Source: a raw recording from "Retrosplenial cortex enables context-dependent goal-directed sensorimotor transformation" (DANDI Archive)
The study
Thirsty head-fixed mice learn to lick for water within 1 s of a 3 ms deflection of one whisker, but only while one of two background noises plays; licking after a tone is always rewarded. The collection was made to ask how context changes the flow of cortical activity from sensation to movement.

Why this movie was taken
It is one excerpt of many, not chosen for content. Awake mouse PB185, left dorsal cortex through the cleared skull, widefield; single cells are not resolved. jRGECO1a (line inferred): brighter means more neuronal population calcium, though blood volume also alters brightness. One dF/F panel, -3.0% (black) to +7.5% (white), minus each pixel's 25th percentile; no haemodynamic or motion correction. Anterior right, lateral up, midline along the bottom; top right corner is outside the brain. Approximate positions (x, y %): whisker S1 (36,42), whisker S2 (34,26), auditory (26,18), tongue/jaw S1 (61,41), tongue/jaw M1 (74,52), anterolateral motor (80,66), whisker M1/M2 (70,81), retrosplenial (43,90). 200 frames, 0-29.85 s, 15 raw frames averaged each (0.15 s). Pixels 27.8 µm; enlarged 2x. Pink noise (whisker not rewarded): whisker deflection 2.9 s, first lick ~4.1 s, no water; whisker 17.1 s, no lick response; no-stimulus trial 25.4 s, no lick response. Other movements are not listed. No laser is listed.

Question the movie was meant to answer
Where and when does cortical signal change, if at all, around whisker deflections, licking and the no-stimulus trial in the unrewarded context?

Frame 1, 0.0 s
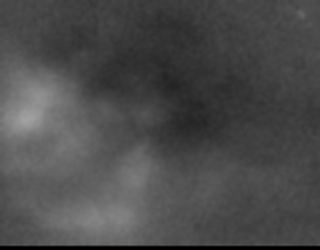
The left dorsal cortex of an awake, thirsty mouse is in a quiet but uneven state before any stimulus, with posterior and medial areas more active than the sensorimotor areas this task needs. jRGECO1a reports calcium entering neurons as they fire, pooled here over many cell bodies and much neuropil. When a whisker is deflected, brainstem and thalamus normally relay the signal to whisker S1 and S2 within tens of milliseconds, and S1 also drives whisker motor cortex. If the mouse decides to lick, anterolateral motor and tongue/jaw areas typically join in. Here pink noise signals that whisker deflection earns nothing, so the test is whether sensory activity still arises and how far it spreads toward licking circuits.

At present, calcium signal is highest in posterior cortex behind whisker S1, probably visual areas, with a weaker band over retrosplenial cortex and a patch medial to whisker S1, perhaps parietal or trunk/limb cortex. Tongue/jaw S1 is among the lowest regions, whisker S1 and S2 show no focal response, and frontal motor areas are low and even. This fits ongoing spontaneous activity without obvious orofacial drive, though uncorrected blood volume could contribute to the pattern.

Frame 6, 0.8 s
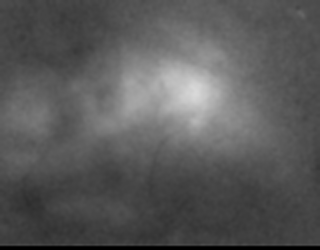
Neurons in tongue/jaw S1 become strongly active about 2 s before the whisker deflection, so this is not a response to it. Calcium first rises at the lateral edge of tongue/jaw S1 by 0.3 s, then builds steadily and is brightest there at 0.8 s. A small separate focus appears near anterior whisker S1 at 0.6 s, and by 0.8 s activity bridges the two areas. Tongue/jaw M1 rises more weakly, while whisker M1/M2 stays low and posterior and retrosplenial activity fades.

The likely cause is an unlisted mouth or face movement, whose touch and proprioceptive feedback would reach S1 through thalamus, with whisking perhaps adding the whisker S1 part. The sensory-first order favours feedback over a cortical motor command, but a spontaneous wave across S1 could look alike. A build-up within half a second fits calcium better than slow blood volume change. The orofacial quiet noted at 0.0 s has therefore ended, leaving an uneven baseline for the coming stimulus.

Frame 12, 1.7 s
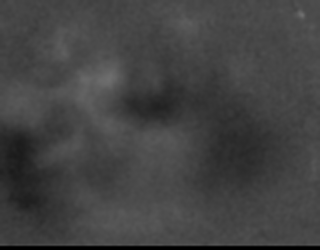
The orofacial sensory cortex goes through two bouts of activity rather than one, both before any whisker stimulus. Tongue/jaw S1 loses much of its calcium signal by 0.9 s and is near background at 1.2 s, while a small focus lights the anterior edge of whisker S1. Lateral tongue/jaw S1 rises again from 1.4 s and peaks more weakly at 1.5 s, with activity reaching back toward whisker S1 and S2. By 1.7 s this has collapsed, leaving a trough between whisker and tongue/jaw S1 and a shallower one near tongue/jaw M1; only a faint patch remains near whisker S2.

Posterior, probably visual, cortex drops sharply at 1.4 s, before the second peak, and the dip then shifts further back. Such fast, local, moving dips suggest brief pauses in ongoing firing more than slow blood volume change, though brain motion cannot be excluded. They make spontaneous waves a stronger rival to the movement explanation I favoured at 0.8 s; repeated mouth movements remain possible.

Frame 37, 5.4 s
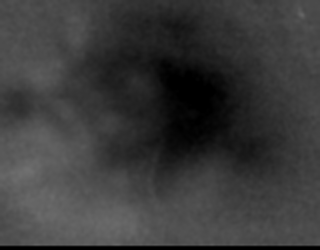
Whisker cortex peaks just before the deflection, spontaneously or with self-generated whisking, so most of its activity at 2.9 s is not evoked. After a one-sample lull across posterior-medial cortex at 2.1 s and another tongue/jaw S1 bout at 2.25 s, anterior whisker S1 surges at 2.7 s together with a frontal patch just posterior to whisker M1/M2, and it is already fading at 2.9 s. The deflection's likely contribution is small: a compact focus in posterior whisker S1 at 3.0-3.15 s, at the site where deflections raise signal in other recordings of this task, including this mouse. At 3.15 s activity also spreads over limb, retrosplenial and frontal cortex with edge distortion, suggesting movement, and is gone by 3.45 s.

At 4.2-4.35 s, just after the first lick, tongue/jaw S1 is strong, tongue/jaw M1 modest and anterolateral motor cortex weak, favouring tongue feedback. At 4.95 s anterior whisker S1/S2 surges again with no listed stimulus and fades within 0.3 s.

By 5.4 s a deep trough covers tongue/jaw S1 and reaches tongue/jaw M1. Reduced firing is possible, but the delay after licking also suits increased blood volume absorbing light.

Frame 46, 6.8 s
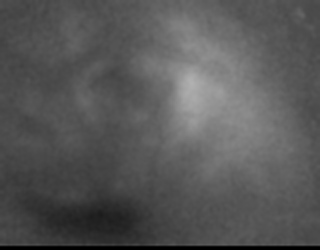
Cortical activity moves through a fast sequence of patches with no listed stimulus, and tongue/jaw S1 swings from its trough to strongly active. At 5.7 s auditory and neighbouring posterior-lateral cortex is raised, along with a strip in front of the trough. A small focus appears at 5.85 s in posterior whisker S1, at the same site as the one after the deflection, so such a focus can arise without a stimulus. It gives way by 6.0 s to a larger patch at the anterior edge of whisker S1, with posterior, probably visual, cortex active too. By 6.3 s activity is mainly medial, from retrosplenial and probable trunk/limb cortex toward whisker M1/M2. Lateral tongue/jaw S1 rises at 6.6 s and strengthens by 6.8 s, spreading weakly into tongue/jaw M1, while retrosplenial cortex falls into a trough.

The trough's rapid break-up and the 0.3 s retrosplenial reversal make paused firing likelier than the blood-volume explanation offered at 5.4 s, though blood may contribute. Spontaneous waves fit this sequence; further, unlisted licks or mouth movements could drive the final rise. Similar strong tongue/jaw S1 activity at the lick is therefore not specific to it.

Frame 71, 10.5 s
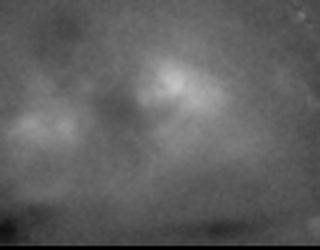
Whisker cortex reaches its strongest activity so far with no listed stimulus, as tongue/jaw S1 flickers and then quietens. At 7.4 s activity concentrates at the posterior edge of tongue/jaw S1 and reaches back along whisker S1. Whisker S1 is intense by 8.0 s, with a weak patch near whisker M1/M2, while posterior, probably visual, cortex is deeply reduced. Posterior and retrosplenial cortex fire in turn at 8.25 s, and at 8.4 s whisker S1 and S2 reach the display maximum as posterior cortex drops again. At 8.7 s S1 is still strong while lateral frontal cortex dips. Self-generated whisking could produce the S1-frontal pairing, but a wave crossing S1 fits too.

Anterior whisker S1 then switches off within about half a second of its peak: a hole opens there by 9.0 s, ringed by active cortex near S2 and along the medial rim. It partly refills at 9.15 s, collapses by 9.3 s, and stays in a trough at 9.9 s. The first reversals, 3-4% within 0.15 s, exceed those in S1 in a calcium-insensitive recording of this task (about 1.5%), so firing probably pauses and resumes; blood volume may prolong the later trough. By 10.5 s it has largely filled, and activity returns between whisker and tongue/jaw S1 and in posterior cortex.

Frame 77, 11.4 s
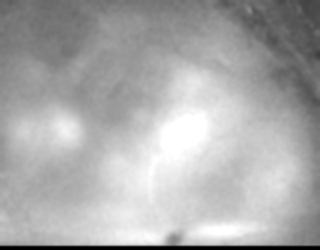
The dorsal cortex switches from local patches to a near-global rise in activity, with the strongest focus in probable forelimb S1, just medial and posterior to tongue/jaw S1. Paired foci between whisker and tongue/jaw S1 persist at 10.8 s as retrosplenial cortex brightens. By 11.1 s activity forms a band from retrosplenial through probable hindlimb/trunk cortex toward forelimb S1, while a posterior, probably visual, focus sharpens. Anterolateral motor and medial frontal cortex join by 11.3 s, then the forelimb focus surges to the display maximum within 0.15 s. Whisker S1 and S2 rise less.

No stimulus is listed. The map closely resembles the one this mouse shows in rewarded licking trials of another recording, including the maximum in the same limb area, so unlisted licking, perhaps with limb or postural movement, is the likely cause, with somatosensory feedback plus arousal spreading activity widely. Medial activity precedes the limb peak, so a spontaneous wave remains possible. Sharpened vessel lines and changes at the brain's edge suggest brain motion, which fits body movement but may exaggerate the global rise.

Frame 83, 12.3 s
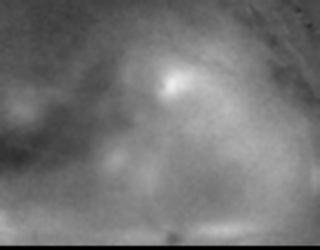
The global surge holds a plateau from 11.4 to 11.7 s and then loses about half its strength within 0.6 s, while the focus of activity shifts from probable forelimb S1 to orofacial S1. Lateral tongue/jaw S1 joins the forelimb focus by 11.6 s, and at 11.7 s the two nearly merge at the display maximum while anterolateral motor cortex stays high and small foci appear in whisker S1 and probable hindlimb/trunk cortex. The forelimb focus then shrinks and no longer stands out from its surroundings by 12.2 s. By 12.3 s the strongest activity is at the posterior-lateral edge of tongue/jaw S1, with only a weak hindlimb/trunk focus.

Limb movement followed by mouth or face movement, such as attempted grooming or licking, could recruit these body maps in turn, though a spreading wave would look similar. Whisker S1 and whisker M1/M2 stay comparatively low, so whisking is a weaker explanation. The fall is slower than the indicator's own decay in Thy1-jRGECO1a mice (half-time 0.11-0.18 s, PMC6181368), so firing probably winds down gradually rather than stopping. Posterior, probably visual, cortex goes furthest below its surroundings, from a broad patch to a trough; suppressed firing or delayed blood volume could explain this.

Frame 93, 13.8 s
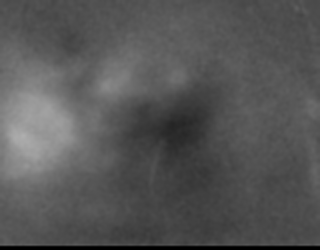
The body-map surge winds down, and activity passes to posterior, probably visual, cortex while probable forelimb S1 falls into a trough. At 12.6 s activity still spans lateral tongue/jaw S1, a brief forelimb focus and a band into probable hindlimb/trunk cortex; by 12.8 s all are weaker. Frontal motor areas settle to a low, even level and the edge distortion fades, consistent with the presumed movement ending.

Posterior cortex then rises at 13.1 s, dips at 13.3 s, and recovers to a strong, broad patch by 13.8 s, when a smaller focus lies between whisker S1 and S2. Reversals this fast favour waxing and waning population firing over blood volume alone, and no stimulus is listed.

The forelimb trough appears at 13.1 s, largely fills at 13.3 s, and is deepest at 13.8 s, about 2 s after that area's peak. The delay suits blood-volume absorption, as after earlier strong bouts, but the brief refilling suggests changing firing is superimposed.

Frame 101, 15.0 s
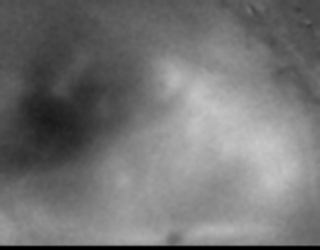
Sensorimotor cortex falls into a deep, widespread lull and then flips to strong activity, about 2 s before the next whisker deflection. Posterior, probably visual, cortex stays active while the forelimb S1 trough spreads at 14.3 s through whisker S1 and toward tongue/jaw M1. By 14.4-14.6 s it covers much of frontal motor cortex, leaving an active island in anterior whisker S1, and at 14.7 s it is deepest as the island fades. At 14.85 s the trough lifts within about 0.15 s, medial cortex brightens from retrosplenial to frontal areas, and posterior activity collapses. By 15.0 s activity arcs from the back of tongue/jaw S1 through tongue/jaw M1 toward anterolateral motor cortex, as posterior cortex enters a trough.

Quiet-wakefulness down-states look similar, so a shared pause in firing is probable; recovery this fast weakens the blood-volume explanation given at 13.8 s. Movement or arousal probably ends it: distortion at the midline and brain edge suggests brain motion, which could exaggerate the rise. The island shifts only about 0.3 mm, as much lateral as forward, and nearly vanishes on the way, so it supports a travelling wave only weakly.

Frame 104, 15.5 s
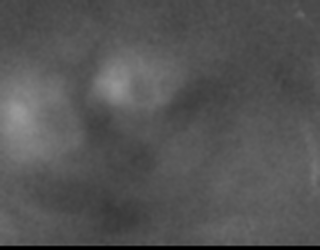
The sensorimotor surge dies away within about 0.3 s, and activity returns to two posterior sites: probable visual cortex and the border between whisker S1 and S2. At 15.2 s the arc through tongue/jaw M1 fades, leaving a focus lateral to whisker-tongue/jaw cortex. The posterior trough meanwhile deepens and shifts forward as its rear edge starts to recover. By 15.3 s that cortex is active at its posterior end, and several weak foci appear around whisker S1 and S2. Both sites strengthen by 15.5 s, while frontal motor areas are low and even.

The trough moving forward with activity following behind it could be a wave of paused, then resumed, firing, though its shift is only about 0.2 mm; filling this fast argues against blood volume alone. The edge distortion also clears, so movement or arousal may have ended. The lateral focus stays put and then fades rather than drifting onward, which gives no further support to a forward wave through S1. The whisker S1/S2 activity precedes the next deflection by over 1.5 s, so it is spontaneous or self-generated.

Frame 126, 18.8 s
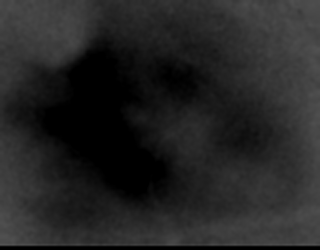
Whisker and orofacial cortex are already rising when the second deflection arrives; activity then spreads briefly over limb and frontal cortex before most of dorsal cortex drops into the deepest lull so far. S1 quietens at 15.9-16.1 s, leaving a patch near auditory cortex. Lateral tongue/jaw S1 and the S1/S2 border peak at 16.5 s and rise again from 16.95 s, before the stimulus. At 17.25 s a compact focus stands out in posterior whisker S1, at the site active just after the first deflection, so it is probably evoked, although one also appeared at 5.85 s without a stimulus. By 17.4 s forelimb S1 is strongest and anterolateral motor, medial frontal and retrosplenial cortex have risen with edge distortion, as at 3.15 s, so movement probably accompanies the spread.

This fades by 17.7 s. Tongue/jaw S1 brightens again at 18.0 s although no lick response is listed, which weakens the tongue-feedback reading at 4.2 s.

A trough opens over limb S1 at 18.15 s. A compact whisker S1/S2 focus interrupts it at 18.45 s, and by 18.75 s a band through posterior whisker S1 reaches the display floor, sparing cortex near auditory. Its abrupt spread suggests a shared pause in firing; delayed blood volume may deepen it.

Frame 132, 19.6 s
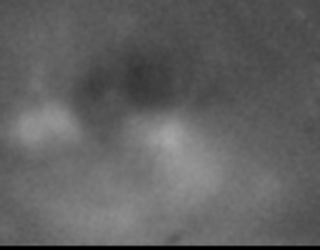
The lull reaches its lowest point at 18.9 s and then breaks up into a rapid alternation of silence and activity, as expected if cortical populations pause together and then resume firing at different sites. At 18.9 s the trough extends into probable visual cortex and across tongue/jaw S1, and most of whisker S1 is still silent apart from faint foci at its medial side. Medial and posterior whisker cortex recover by 19.1 s, but at 19.2 s the sensorimotor lull returns, deepest around tongue/jaw S1. At 19.4 s a compact focus surges between whisker and tongue/jaw S1, ringed by reduced signal, then collapses by 19.5 s. By 19.6 s activity lies in probable visual cortex and in limb S1, extending toward whisker M1/M2, with only a shallow lateral trough left.

Reversals within 0.15 s make blood volume a smaller contributor than I suggested at 18.8 s. The lateral focus falls about as fast as the indicator can follow, given half-decay times of 0.11-0.18 s in Thy1-jRGECO1a mice (PMC6181368), so its neurons probably stopped firing almost together. More than 2 s after the deflection, this is probably spontaneous, though unlisted movement remains possible.

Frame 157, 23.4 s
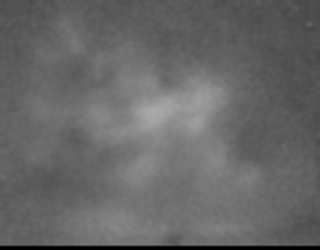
Orofacial sensory and motor cortex become active together without a listed stimulus, whisker cortex then pairs with a frontal motor site, and tongue/jaw S1 surges again at the end. At 20.3 s a deep trough covers medial cortex between whisker S1 and retrosplenial cortex, while whisker S1/S2 and lateral tongue/jaw S1 are raised. From 20.4 s a band runs from lateral tongue/jaw S1 through tongue/jaw M1 toward anterolateral motor cortex, dips at 20.7 s, and peaks at 21.15-21.3 s together with probable visual cortex. Mouth movement or unlisted licking is plausible, but there is little edge distortion, and a wave could also do this.

Whisker S1/S2, in a trough at 20.9 s, is strongly active at 21.45 s, and a frontal focus near whisker M1/M2 stands out at 21.6 s. S1 quietens by 22.05 s while diffuse frontal activity lingers. A compact anterior whisker S1 focus returns at 22.65 s with a frontal patch, joined by tongue/jaw S1 and retrosplenial cortex at 22.8 s. Self-generated whisking or spontaneous S1-motor coupling could explain this, as for the similar pairing just before the first deflection.

Tongue/jaw S1 peaks at 23.25 s; by 23.4 s moderate activity centres between whisker and tongue/jaw S1, an uneven baseline 2 s before the no-stimulus trial.

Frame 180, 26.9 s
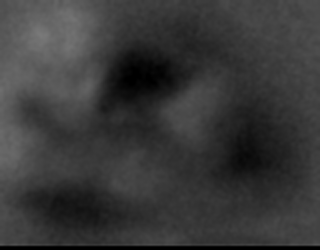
Orofacial cortex becomes strongly active about 0.9 s into the no-stimulus trial, with no whisker input to explain it and no lick response listed. Before the trial, at 24.6 s, probable visual cortex is in a deep trough while a compact focus appears between whisker and tongue/jaw S1, near the 19.4 s site, so the same local population probably fires both times. It returns weakly at 24.9 s and gives way to a trough by 25.05 s.

Around trial onset, at 25.35 s, retrosplenial, limb and frontal cortex rise for a single sample with slight edge distortion, as after both deflections, so this broad rise does not require a whisker stimulus. At 25.65 s activity is limited to probable hindlimb/trunk cortex and weak whisker S1 signal, and at 25.95 s a small focus lights anterior whisker S1. Tongue/jaw S1 then peaks at 26.25-26.4 s, spreading into M1 and weakly toward anterolateral motor cortex while whisker S1 is low, and peaks again at 26.7 s. Mouth movement not counted as a lick, or a spontaneous wave, could explain this; it further weakens a lick-specific reading of 4.2 s.

At 26.9 s separate troughs cover anterior whisker S1, frontal orofacial motor and posterior-medial cortex. The whisker S1 site was active 0.9 s earlier, so delayed blood volume may contribute, but the abrupt final drop favours paused firing.

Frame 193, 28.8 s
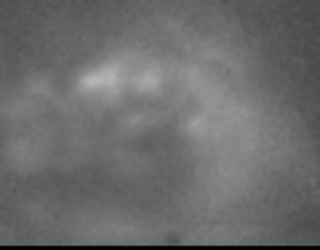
Whisker cortex rebounds from its pause into strong activity about 2 s into the no-stimulus trial, with no whisker deflection to drive it. By 27.2 s a compact focus occupies the former trough near the S1/S2 border, while probable visual cortex is strong. At 27.4 s activity fills whisker S1 and reaches S2, a frontal patch appears just lateral to whisker M1/M2, and tongue/jaw S1 falls into a trough. Refilling within 0.3 s supports the paused-firing reading at 26.9 s.

This S1-frontal pairing resembles those at 2.7 s, before the first deflection, and at 21.6 s, so it is not specific to a stimulus. Self-generated whisking or spontaneous coupling could explain it.

By 27.9 s whisker S1 has largely quietened, with weaker activity at the back of tongue/jaw S1 and in orofacial motor cortex. Anterior whisker S1 dips at 28.2 s, tongue/jaw S1 flares briefly at 28.35 s, and anterior whisker S1 reactivates at 28.5 s. By 28.8 s the stronger focus lies further back, near S1/S2, with broad, moderate activity through tongue/jaw S1 and M1. This alternation fits waves of ongoing firing better than a trial-locked response.

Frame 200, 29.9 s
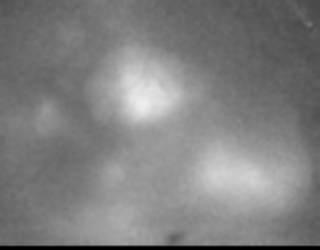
Activity passes from orofacial S1 to a compact site at anterior whisker S1, and a frontal motor area follows, over 4 s after no-stimulus trial onset. At 28.9 s whisker S1/S2 and lateral tongue/jaw S1 rise, while posterior-medial cortex dips briefly; tongue/jaw S1 dominates at 29.1 s and fades by 29.4 s. The site between whisker and tongue/jaw S1 is already strong at 29.25 s and surges again at 29.55 s, when tongue/jaw S1 and lateral frontal cortex are quiet; it reaches the display maximum at 29.7 s as tongue/jaw S1 recovers.

A frontal patch between whisker M1/M2 and anterolateral motor cortex appears weakly with the site at 29.25 s, again at 29.55 s, and is still strengthening at 29.85 s, when the S1 focus is declining. S1 drive to motor cortex could contribute, but direct transmission takes only milliseconds, so continuing whisking or a slower wave is likelier. Slight edge distortion suggests movement. The site recurs from 2.7, 4.95, 19.4 and 24.6 s, strengthening the local-population reading. Across this movie, a compact posterior whisker S1 focus and then a brief broad rise follow both deflections, but each also occurs without one (5.85 s; 11.4 and 25.35 s), so single trials cannot prove an evoked response.

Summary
The dorsal cortex of this awake mouse is continuously active, and neuronal populations in its body maps and motor areas rise and fall within fractions of a second. Whisker or tongue input normally reaches S1 through thalamus and can then engage motor cortex, but most activity here had no listed trigger. Posterior, probably visual, cortex was active at 0.0 s, then tongue/jaw S1 before any stimulus (0.8, 1.5, 2.25 s). Anterior whisker S1 peaked at 2.7 s, before the first deflection, and tongue/jaw S1 was strong just after the first lick (4.2 s). Whisker S1 reached the display maximum spontaneously or with whisking (8.4 s). A near-global surge centred on probable forelimb S1 (11.4-11.7 s) resembled this mouse's map during rewarded licking in another recording, suggesting unlisted licking or body movement. Deep lulls followed at 14.3-14.7 and 18.6-19.2 s, each breaking up abruptly. Orofacial cortex peaked at 21.2, 23.25 and 26.3 s, and anterior whisker S1 with frontal motor cortex at 29.6-29.9 s. Paused firing probably explains the fastest troughs; blood volume may deepen the delayed ones.

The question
The movie answers this partly. Most whisker S1 activity around the deflections was already under way before them (2.7 and 16.95 s). The best candidate for a whisker response is a compact focus in posterior whisker S1, at 3.0-3.15 s and 17.25 s, at the site that responds in other recordings of this task. A brief broad rise over limb, retrosplenial and frontal cortex came with it or just after (3.15, 17.4 s), with edge distortion suggesting movement. A similar focus appeared without a stimulus at 5.85 s, and similar broad rises at 11.4, 15.0 and 25.35 s, so neither is proven to be evoked. Just after the first lick, tongue/jaw S1 was strong, with weaker M1 (4.2 s), but it was as strong elsewhere (0.8, 6.8, 18.0 s). In the no-stimulus trial, a one-sample broad rise near onset (25.35 s) was followed by orofacial cortex (26.3 s) and whisker S1 (27.4 s). Many aligned trials, rewarded-context trials and video are needed.

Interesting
1. A compact site in anterior whisker S1, toward tongue/jaw S1, surged at 2.7, 4.95, 18.45, 19.4, 22.65, 24.6 and 29.7 s. It could be a face or whisker representation driven by movement, or a local source of spontaneous activity. I am fairly sure it recurs, unsure why. Mapping S1 by touch and filming the face would separate these.

2. Posterior, probably visual, cortex often opposed sensorimotor cortex (0.0, 8.0, 13.8, 15.0 s), but both were active at 19.6, 21.3 and 27.2 s. Arousal or movement could shift the balance between them. My confidence is low to moderate; correlation across sessions with pupil and movement tracking would test it.

3. Strong activity was sometimes followed by a trough at the same site, after about 0.5-2 s (tongue/jaw S1 at 4.2-5.4 s, whisker S1 at 8.4-9.9 s, forelimb S1 at 11.7-13.8 s). Local firing suppression or blood absorption could cause this. The whisker S1 trough opened, partly refilled and closed in 0.15 s steps larger than those in S1 in a calcium-insensitive recording, so its onset is probably neuronal; the slower ones stay open. Haemodynamic correction with simultaneous electrophysiology would decide.

